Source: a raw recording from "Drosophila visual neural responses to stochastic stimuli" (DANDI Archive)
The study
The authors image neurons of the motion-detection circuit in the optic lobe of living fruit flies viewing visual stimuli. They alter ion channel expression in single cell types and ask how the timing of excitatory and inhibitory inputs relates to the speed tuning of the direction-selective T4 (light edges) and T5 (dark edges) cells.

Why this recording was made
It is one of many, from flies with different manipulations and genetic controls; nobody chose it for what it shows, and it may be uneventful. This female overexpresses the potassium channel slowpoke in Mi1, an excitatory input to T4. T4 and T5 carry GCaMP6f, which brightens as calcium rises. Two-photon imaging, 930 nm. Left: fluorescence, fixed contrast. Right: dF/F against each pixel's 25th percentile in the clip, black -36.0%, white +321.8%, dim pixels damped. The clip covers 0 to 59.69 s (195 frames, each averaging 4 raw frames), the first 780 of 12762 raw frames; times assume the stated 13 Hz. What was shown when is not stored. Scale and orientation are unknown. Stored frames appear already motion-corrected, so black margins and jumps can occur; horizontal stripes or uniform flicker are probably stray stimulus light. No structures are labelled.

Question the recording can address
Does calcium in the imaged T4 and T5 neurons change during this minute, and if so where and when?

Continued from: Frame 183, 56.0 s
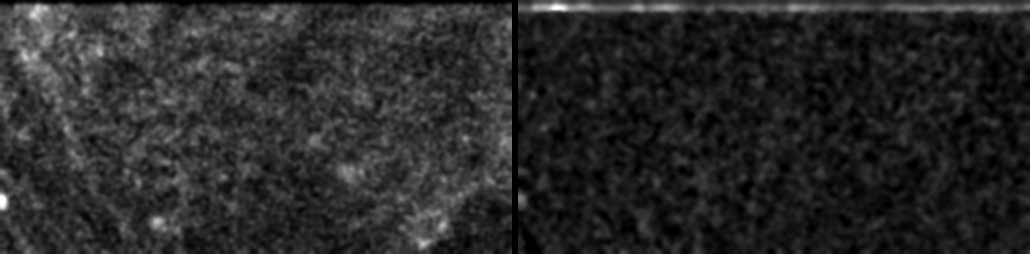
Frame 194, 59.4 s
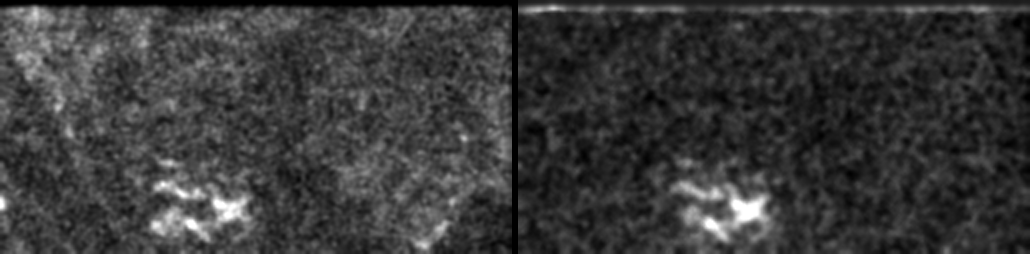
A group of T4 and/or T5 processes is strongly excited again, about 12 s after the fourth wave. Calcium was at baseline through 58.8 s and rose faintly at 59.1 s. By 59.4 s it fills a compact patch beside a persistently bright spot, with branching processes and clumps at the top of the dF/F scale. The flanking fibres largely hold their places and no other patch lights up, so tissue shift cannot explain it.

The active processes are largely those that opened the first wave at 11.4 s, 48.0 s earlier, in nearly the same pattern. The same cells are therefore probably being driven by the same stimulus, and they still respond as strongly as the scale can show, so the intervening silences reflect absent drive rather than failing cells. The background light has been rising since about 56.5 s, which again fits a light edge and favours T4. The joined outlines suggest neurites or adjacent terminals of a few neighbouring cells. The bright spot itself gains less dF/F, as expected if its resting fluorescence is high.

One frame cannot show an advance, but the match predicts a step away from the spot as in the first wave. The clip is about to end.

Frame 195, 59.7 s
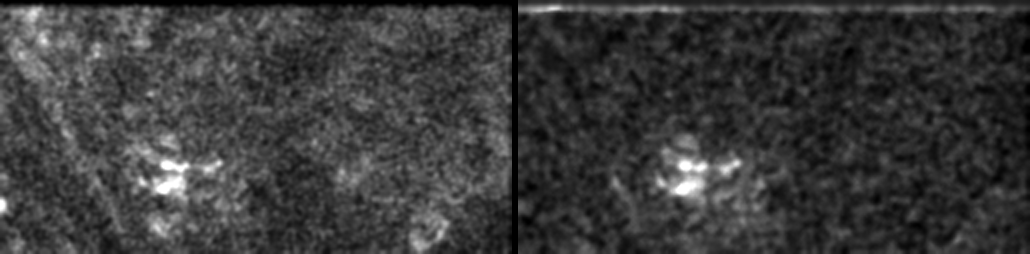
The excitation has shifted to a neighbouring set of T4/T5 processes. In 0.3 s, the branching process and the clump that saturated dF/F at 59.4 s have sunk to haze. The moderately active stretch on the side toward the closest fibre strand has strengthened to saturation, joined by new puncta beyond it. This pattern closely matches the first wave at 11.7 s, so it is very probably the second step of a fifth wave, with the same neurites or boutons recruited in the same order 48.0 s later while calcium clears behind them.

The fibre beside the persistent bright spot has gained a thin dF/F streak, as it did at this stage of the first wave, so axonal calcium is likely. The spot keeps its place, which argues against simple drift, though a slight tissue shift is present.

Over this minute, calcium does change: brief, local, travelling responses occur in one region while most neuropil shows none. Strong waves came while the background light was rising and weak ones while it was falling, which suggests T4 responding to light edges and T5 to dark ones. The stimulus is not recorded, so this remains an inference, and what slowpoke in Mi1 changed is unresolved.

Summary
T4 and T5 neurons combine excitatory and inhibitory inputs that differ in timing across neighbouring points in space, and from this compute local motion direction; GCaMP6f reports the resulting calcium. Most of the imaged neuropil showed no local response, but processes in one region were excited in five brief episodes. At 11.1-13.9 s, strong activity travelled from beside a bright spot to the edge of the imaged field, ending with a group beside the nearer flanking strand. A weaker wave took a similar course at 23.1-25.2 s. A strong third wave, at 33.2-35.4 s, ran from strand and edge inward, roughly reversed, and a weak fourth followed in that inward order at 46.2-47.1 s. From 59.1 s to the end, a strong fifth repeated the opening of the first. A uniform background, present outside the tissue too, rose during the strong waves and fell during the weak ones. It is probably stray screen light, so light and dark edges crossing adjacent receptive fields are the likely cause, with calcium clearing quickly behind them.

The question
Yes: calcium in the imaged T4/T5 neurons changes during this minute. It rises in five brief episodes, mainly in the neuropil between the bright spot, the nearer strand and the field's edge, with rest at 13.9-22.8, 25.5-32.9, 35.7-45.8 and about 47.7-58.8 s. Many processes saturate the dF/F scale in waves one, three and five; waves two and four are smaller and dimmer. The uniform lift of about 40% in dF/F at 12.6-20 s and 37-44 s is mainly light, not calcium. Three other flies of this dataset, two of them genetic controls, also respond at about 11-14 and 33-35 s, which supports a shared stimulus. Cell type is inferred only from the light, and any slowpoke effect remains unanswered.

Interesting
1. Strong waves came with rising light and weak ones with falling light, alternating about every 12 s. T4 responding to light edges and T5 to dark ones would explain this, since they are the ON and OFF motion detectors (PMC5582866). I am confident of the pairing but not of the cell types, and the plane may simply hold fewer responsive T5 processes. Recorded edges with T4- or T5-specific labelling would test it.

2. Activity crossed nearly the same region in opposite orders, and parallel fibres in the flank lit in the matching order: the one beside the spot before the outer one at 11.7-12.6 s, and after it at 34.2-34.8 s. They kept their positions, so axons or cell-body fibres arranged by receptive field are more likely than focus shifts. Waves one and five, 48.0 s apart, lit nearly the same processes in the same order. Intermingled subtypes preferring opposite directions, or weak direction selectivity, could explain the reversal; subtype-specific labelling would separate them.

3. Two compact structures behaved unlike the arbors. The bright spot lost about a third of its brightness over the minute while the neuropil barely changed, perhaps through local bleaching or slow drift out of the plane. A ring-shaped body at the strand's head brightened at 34.8 s and took about three seconds to fade, perhaps a cell body clearing calcium slowly. I am sure of both changes but not of their causes; a calcium-insensitive marker and a volume scan would help.

